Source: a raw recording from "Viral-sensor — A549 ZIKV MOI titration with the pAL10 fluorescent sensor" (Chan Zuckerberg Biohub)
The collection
Live A549 human lung adenocarcinoma cells carrying a fluorescent Zika-virus sensor were filmed on a Dragonfly confocal, as part of a viral-sensor timelapse effort. There is one uninfected well and one well each at MOI 0.2, 1 and 5, with 16 fields per condition. Fields of a well can overlap, so they are not independent replicates.

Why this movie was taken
It is one field of the uninfected control, with no virus; it was not selected for any event. Left: sensor fluorescence (white), the archive's projection, which may not span the whole cell depth; reduced in size, gamma 0.7, fixed contrast, brightest parts may saturate. Right: label-free phase, one plane of the same field. From general knowledge, not the record, such sensors are anchored in the endoplasmic reticulum and move into the nucleus once cut by the viral protease. Scale 0.412 µm per pixel; 100 frames, 30 min apart, 0 to 49.5 h after the first frame. Time since infection is not recorded. No correction for bleaching, drift or focus.

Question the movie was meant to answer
Without virus, where is the sensor signal in the cells, and do its location, its brightness, or the cells' number and shape change over about two days?

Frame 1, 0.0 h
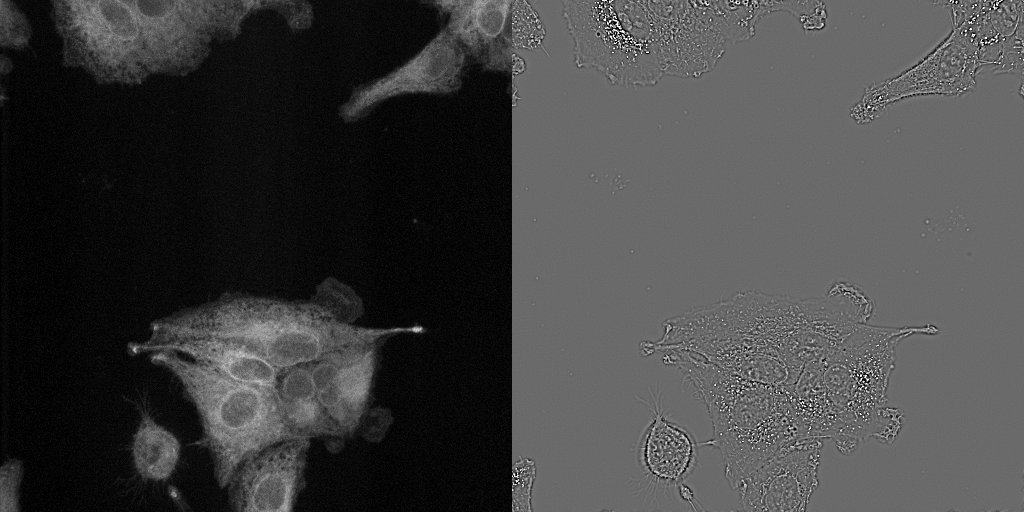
These A549 lung carcinoma cells make a Zika sensor that, in designs of this kind, is held on the endoplasmic reticulum by a membrane anchor. The ER is continuous with the outer nuclear membrane, so an intact sensor should fill the cytoplasmic network and outline each nucleus. When the viral NS2B-NS3 protease cuts it, the fluorescent part is freed to enter the nucleus. With no virus here, this well tests whether the sensor stays put while cells crawl, divide, age or die over two days.

At the start the sensor looks uncleaved: it spreads as a fine mesh through the cytoplasm, draws a bright rim around most nuclei, and is dimmer inside them. The faint nuclear signal may be light from ER above and below, or a little free sensor. Small dark holes in the mesh are probably organelles or droplets that exclude it.

The cells are sparse, gathered in a tight central island and groups at the field edges, with much open substrate to grow into. The island is motile: thin, ruffled lamellipodia carry little sensor, as expected where ER is scarce, while narrow tails end in bright tips. Beside it, a compact cell bristling with fine fibres has probably retracted, perhaps around division.

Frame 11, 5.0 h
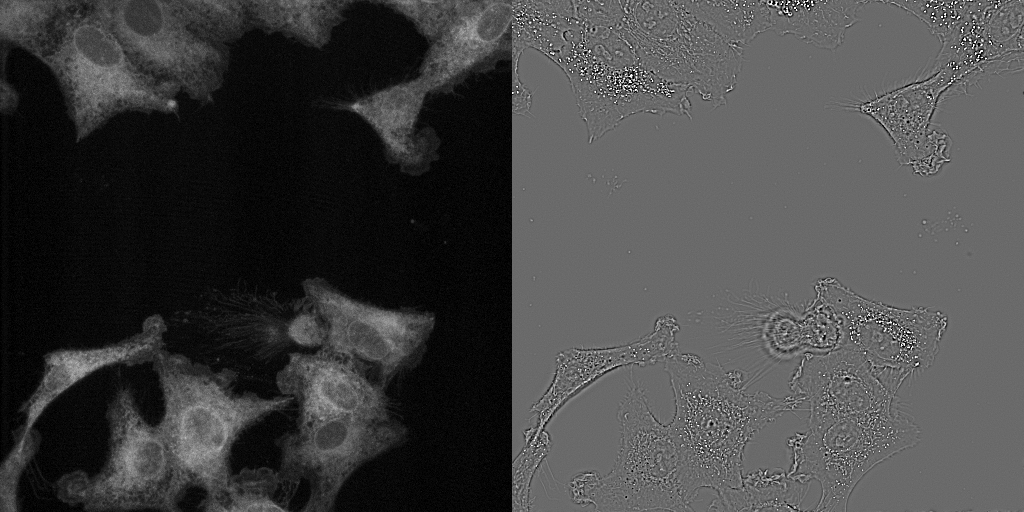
The island is loosening into separate migrating cells, and two cells divide or appear to. The compact cell from the start was entering mitosis: at 0.5 h it is a single, nearly perfect sphere held by retraction fibres, and by 1.0 h two bodies lie end to end in its place. At 1.5 h a thin strand joins these daughters, and then both spread and elongate.

Between 2.5 and 4.0 h island neighbours pull apart, with fine strands bridging the gaps, as when adhesions hold while cell bodies contract. The large flat cell on the island's upper edge is still spread with a clear nucleus at 4.0 h. At 4.5 h it has contracted behind a fringe of retraction fibres and its nuclear outline is hard to find. By 5.0 h it has drawn in fully, leaving a broad fan of fibres that marks its former footprint. Phase shows two adjoining round bodies there, only one clearly sensor-bright. They are probably daughters at different heights, but no chromosomes are visible and detachment or death remains possible.

Through all this the sensor stays cytoplasmic and nuclei remain dimmer, so neither crawling nor reshaping sends it into nuclei.

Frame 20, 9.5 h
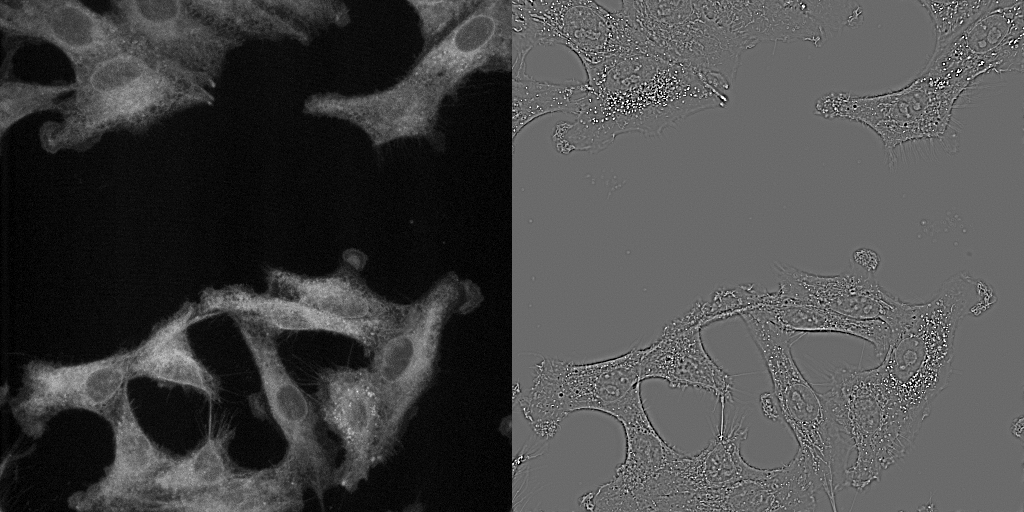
The round pair at 5.0 h was a dividing cell, which settles the doubt about detachment or death: by 6.0 h both bodies have flattened into neighbouring cells with dim, rimmed nuclei, one re-covering the ground marked by the retraction fibres. Those fibres probably helped guide this fast respreading.

Another division follows within an hour. A broad island cell still has an intact nuclear outline at 7.0 h. At 7.5 h it has drawn in to a compact body ringed by retraction fibres, its nuclear rim gone and a dark patch at its centre, probably condensed chromosomes that the mitotic ER is kept off. By 8.0 h two small, thick cells sit in its place, and they spread by 9.0 h. At 9.5 h a thin strand joins them, perhaps an intercellular bridge or just an adhesive tether. At 8.0 h their nuclei are hard to distinguish, probably because the cells are thick and their nuclei newly re-formed; this is not evidence of cleavage.

The island has opened into a chain of stretched cells around gaps. One cell carries bright sensor puncta, perhaps clustered ER or degradative vesicles, yet its nucleus stays dimmer. Spread cells still show no nuclear accumulation.

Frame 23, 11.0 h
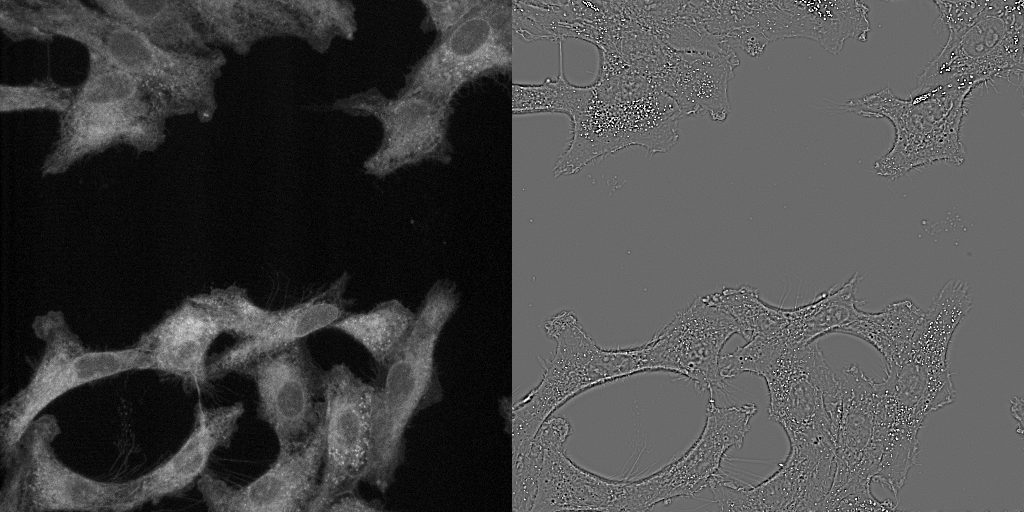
The island keeps coming apart because its cells pull on one another while still partly stuck. A lower cell's broad link to its upper neighbour thins to a cord by 10.0 h and has parted by 10.5 h, so two gaps merge. It leaves fine fibres on the substrate, which by 11.0 h have become rows of sensor-bearing beads. These are probably pinched-off membrane remnants, perhaps migrasome-like, meaning a little sensor is shed with them.

The thin strand between the daughters, in contrast, survives all 1.5 h, bending and shifting as they move. Phase shows a small dense swelling on it, near the upper cell at 10.0 h and nearer the lower cell at 11.0 h. That favours an intercellular bridge with a midbody over a simple tether, though the swelling could be a membrane remnant.

The slender cell in the middle lets go of its upper attachment between 10.5 and 11.0 h and becomes compact. In the upper right group, a cell thins its long tail, then mostly withdraws it, the usual end of a crawling step. Nuclei stay rimmed and dimmer throughout, including in the cell with puncta.

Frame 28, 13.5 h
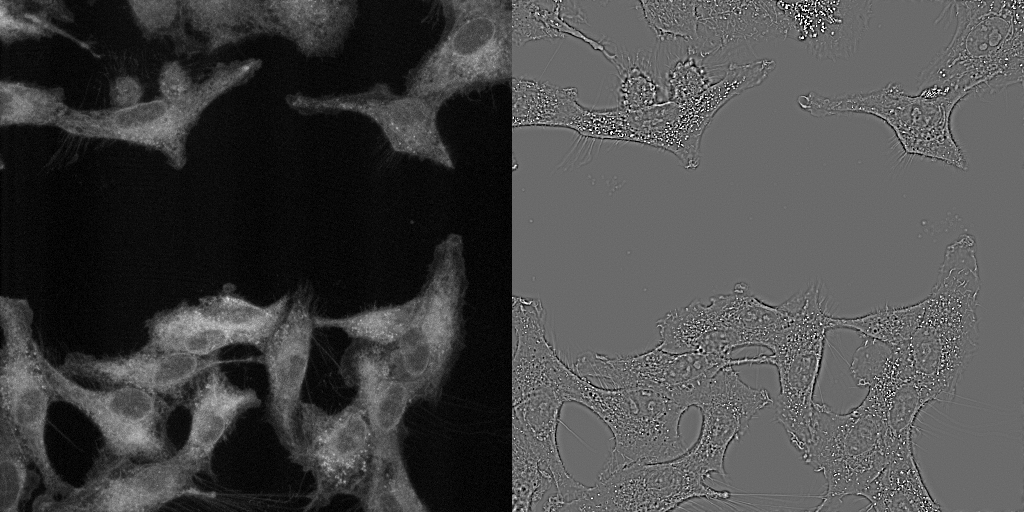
Division recurs alongside the crawling: in the upper left group, a spread cell has drawn in sharply by 13.0 h, and at 13.5 h two small round bodies ringed by retraction fibres sit beside its neighbour. This is probably a fresh division, though respreading is needed to confirm it.

In the island, the left-hand cell's link to its neighbour thins to a thread at 12.0 h, yet a ruffling lamellipodium restores contact by 12.5 h. That cell then crawls into the large gap and covers the beaded trail, so the gap closes by migration. The strand between the likely daughters lasts to about 12.5 h but is not distinguishable at 13.5 h, perhaps cut by abscission, broken or hidden. A cell entering from the right joins the cluster.

The upper right cell re-extends a ruffle-tipped process where I described a withdrawn tail, so it was probably a probing protrusion. Nuclei in spread cells remain dimmer than cytoplasm.

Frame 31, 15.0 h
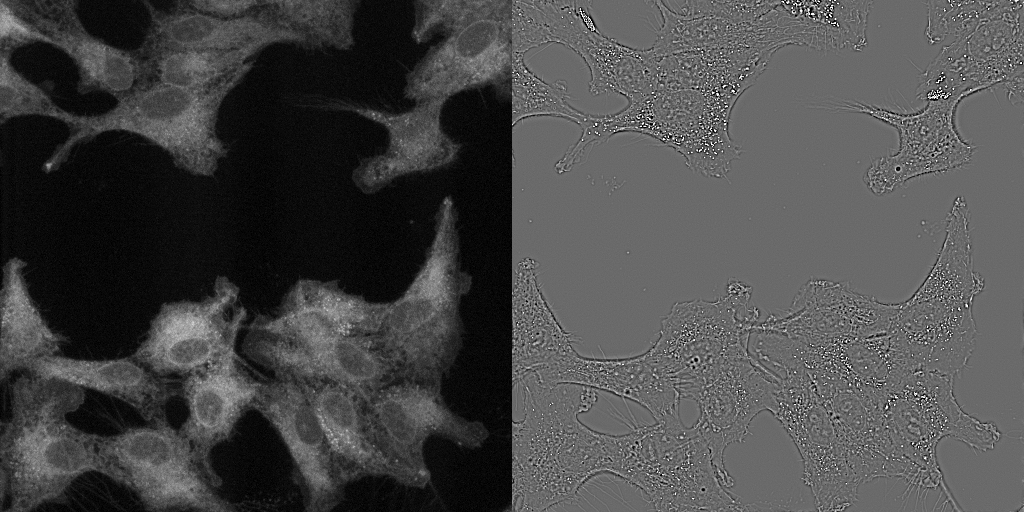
The two round bodies in the upper left group were dividing: by 14.0 h they have flattened, and by 14.5 h each site holds a spread cell with a dim nucleus. That confirms the division, and again shows that mitotic exit leaves the sensor outside the re-formed nuclei.

The upper right cell reverses its polarity. It builds a ruffling lamellipodium on its lower side from 14.0 h, while its long process thins and, between 14.5 and 15.0 h, abruptly shortens to fine retraction fibres. Tension from the new front probably helped tear loose the old, weakening adhesions.

The island repeats this slow-build, fast-release pattern. Its upper-edge cell is stretched between neighbours at 14.5 h; by 15.0 h its left link has become thin strands and its nucleus seems to have shifted sharply right. Meanwhile, the slender middle cell detaches from its upper footprint and flattens, and spreading neighbours close the gap beside it.

Even these strongly deformed nuclei remain rimmed and dimmer than the cytoplasm.

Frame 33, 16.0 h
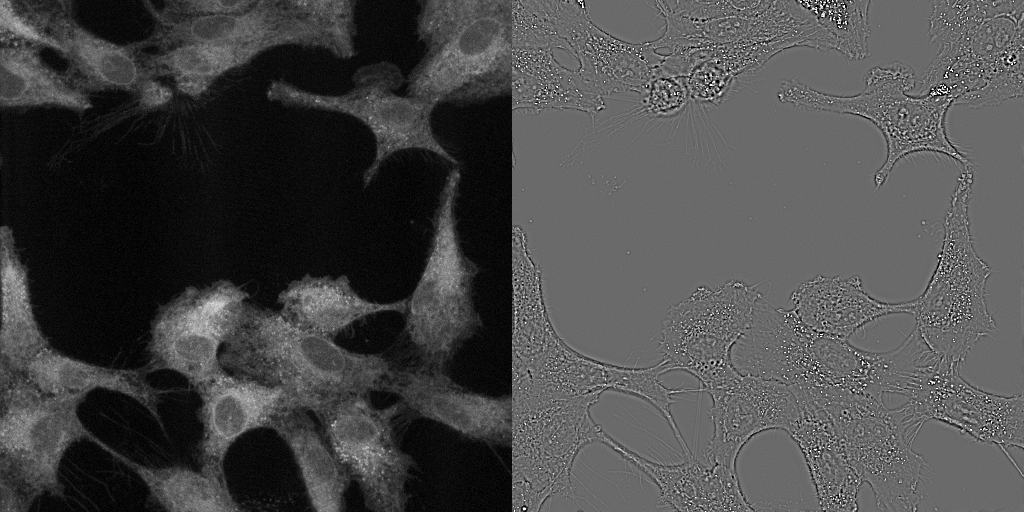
Another cell in the upper left group has divided, quickly. It is spread with a clear nucleus at 15.0 h. By 15.5 h it has drawn in, its nuclear outline hard to find, perhaps because the envelope is breaking down. At 16.0 h phase shows two round bodies ringed by retraction fibres. They look sensor-poor probably because most of each body stands outside the imaged depth; respreading must confirm the division.

The upper right cell did not keep its reversed polarity. By 15.5 h it rebuilds a blunt process along its old fibres, and by 16.0 h the lower front has narrowed to a tail while a new ruffle forms above. It now touches the tall island cell's tip, linking the two groups.

In the island, a central cell pushes a thin lamella leftward; sparse ER mesh at its front at 15.5 h becomes fuller by 16.0 h, consistent with ER following the advancing edge. The upper-edge cell's right link thins to a cord as a gap opens. Resolved nuclei stay dimmer.

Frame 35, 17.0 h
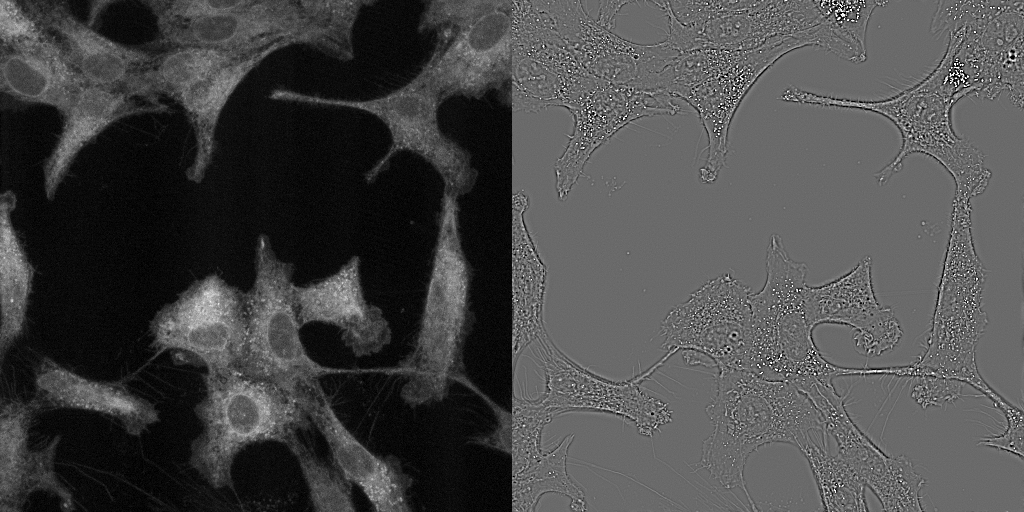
The round pair in the upper left group was a dividing cell, as respreading now confirms. One daughter already has a long, broad-tipped process at 16.5 h while its sister is still compact. By 17.0 h both have dim nuclei and tapered processes in the open space where the retraction fibres lay, consistent with those fibres guiding outgrowth.

The island is breaking up under tension. Its upper-edge cell loses the right link by 16.5 h, recoils into a compact wedge trailing fine fibres, then by 17.0 h pushes a sensor-poor ruffle back into the gap. The central cell replaces its leftward lamella with an upward protrusion and its nucleus turns upright, while its broad connection to the right-hand cell is drawn out into a cord. Shifting traction probably reorients the nucleus.

The upper right cell switches again: its upper ruffle disappears, and a lower lamella meets the tall cell's tip. Clearly resolved nuclei stay rimmed and dimmer than the cytoplasm.

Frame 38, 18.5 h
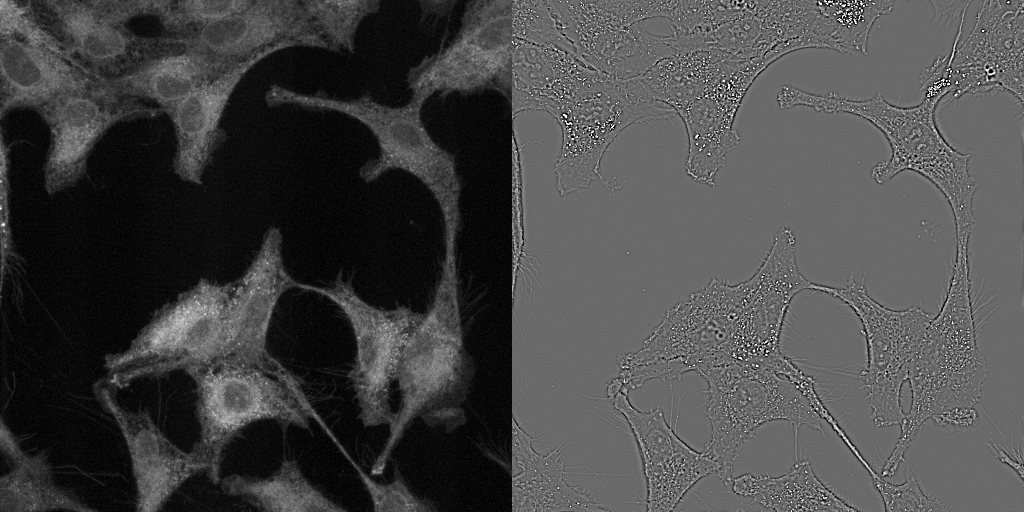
The island's outer cells are crawling away while still tethered, so broad contacts are drawn into cords, some of which fail. The upper-edge cell's ruffle proved productive: by 17.5 h it has become a downward lobe, the sensor-bearing cytoplasm fills in by 18.0 h, and the nucleus lies well down the arm at 18.5 h, where the cell abuts the tall cell. Its link to the central cell is now a curved cord, probably a tensed trailing attachment. The central cell's older cord to the tall cell thins at 17.5 h and is reduced to fine strands by 18.5 h. A lower cell moving away still keeps its long tether.

On the left, a slender process with a bright tip lengthens beneath the left-hand cell and meets a neighbour that has reoriented, so contacts form as others are lost.

The central nucleus tilts and loses contrast as its cell narrows, probably from overlying ER rather than cleavage; nuclei in flatter cells stay clearly dimmer.

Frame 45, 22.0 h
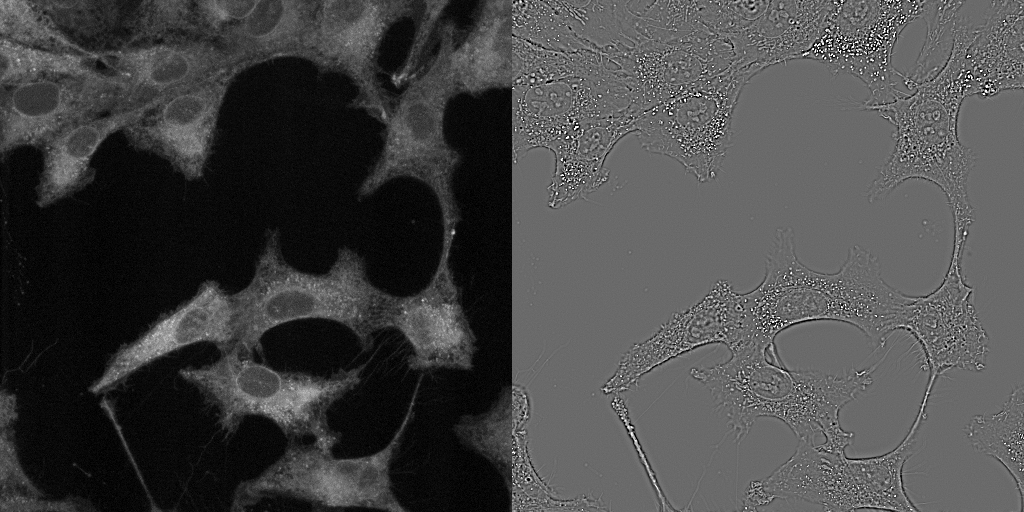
The central cell turns its cord into a path for re-spreading rather than losing it. The curved link pulls straight by 19.0 h while a ruffle appears at its base. The lamellipodium then advances along it, and by about 20.0 h the cell arches across the gap to the former upper-edge cell, making a broad contact by 21.0 h. My picture of a trailing attachment was therefore incomplete: it was also a guide for new protrusion.

Other contacts fail. The lower cell with bright perinuclear ER reaches that same neighbour at 20.0 h, but has pulled back by 21.0 h, leaving retraction fibres. The tall cell crawls away downward, drawing out a tether, and the lower-left cell leaves only a long tail in view. The upper right cell keeps its long process until 21.5 h, then withdraws most of it within 30 min.

As the central cell flattens, its nucleus becomes a clear, dim oval, supporting overlying ER rather than cleavage as the cause of its earlier low contrast.

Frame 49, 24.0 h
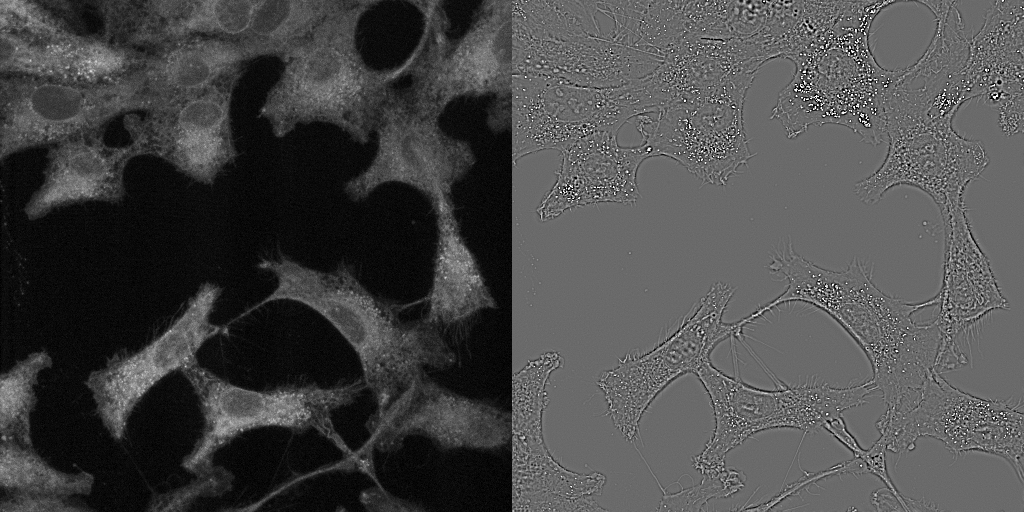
The central cell turns its traction from sideways to downward, trading two contacts for a new one. At 22.5 h it starts an arm beside the gap, and by 23.0 h this ends in a bright, narrow tip. The arm broadens, a thin ruffle forms on its right at 23.5 h, and by 24.0 h it meets a cell arriving from the right. Its nucleus tilts into line with the arm, while the links to the left-hand and right-hand cells thin to cords.

The right-hand cell again uses a link as a track: the cord to the upper right cell is thinnest around 23.0 h, then widens within an hour as the cell elongates along it and releases its lower tether. The lower-left cell's tail leaves the view by 23.0 h, probably by retraction, and the upper cells push fronts into open ground.

The right-hand cell's nucleus becomes hard to resolve as its body narrows, probably from overlying ER; nuclei in flatter cells stay dim.

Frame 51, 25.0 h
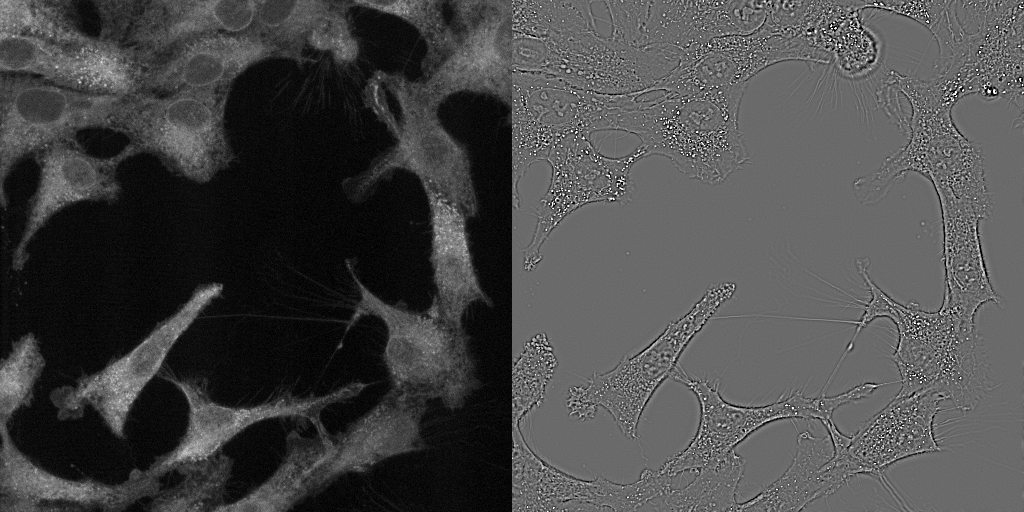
The central cell completes its turn by releasing its old leftward arm, another slow-build, fast-release step. At 24.5 h the arm is a slim arch, still corded to the left-hand cell, while the nucleus has already moved down and right. By 25.0 h the arm has recoiled to a short stub, leaving a wide fan of retraction fibres and one long thread to its neighbour. Pull from its new contacts on the right probably helped break the weakening adhesions. The left-hand cell, largely freed of that link, narrows into a spindle with a ruffled or blebbing lower end. The cell arriving from the right also draws in its trailing side, leaving fibres behind it.

In the upper group, a granule-rich cell appears to enter mitosis. At 24.5 h it is still spread, but phase no longer shows the outline and nucleoli of its nucleus, and the sensor surrounds a kidney-shaped dark area, probably condensing chromosomes. By 25.0 h it is a compact, thick, two-lobed body trailing fibres, so two gaps merge. The lobes may already be daughters; respreading must confirm this.

Nuclei resolved in spread cells remain dimmer than cytoplasm.

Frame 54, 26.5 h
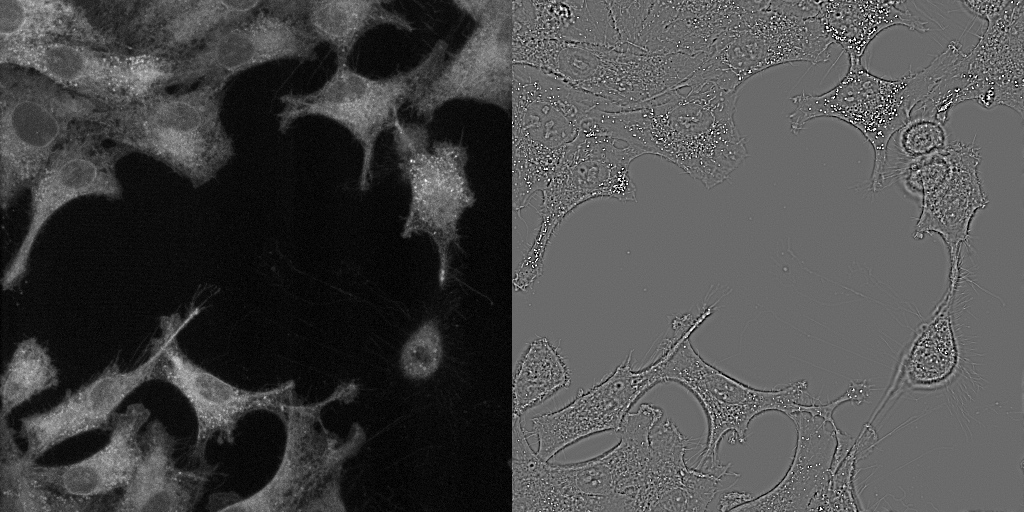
Mitosis is now remodelling the upper and right-hand groups, and the granule-rich cell has almost certainly divided. By 25.5 h two granule-rich bodies lie side by side where one cell stood, and by 26.0 h both are spreading, still joined by a narrow neck. Such a neck between fresh daughters is probably cytoplasm that has not yet separated.

The upper right cell is still spread at 25.5 h and draws in at 26.0 h; by 26.5 h two round, sensor-poor bodies sit there, probably a fresh division standing largely outside the imaged depth. The central cell withdraws its stub, stretches into a spindle by 26.0 h, then becomes a thick teardrop held by cords and fringed with retraction fibres. It may be entering mitosis, but release of tension is an alternative.

The left-hand cell crawls down and left: its front broadens, its nucleus follows, and its rear thins to a sensor-bright tail. Its neighbour re-spreads along their connecting thread, pushing a ruffle across that tail while releasing its lower end. Resolved nuclei in spread cells remain dimmer than cytoplasm.

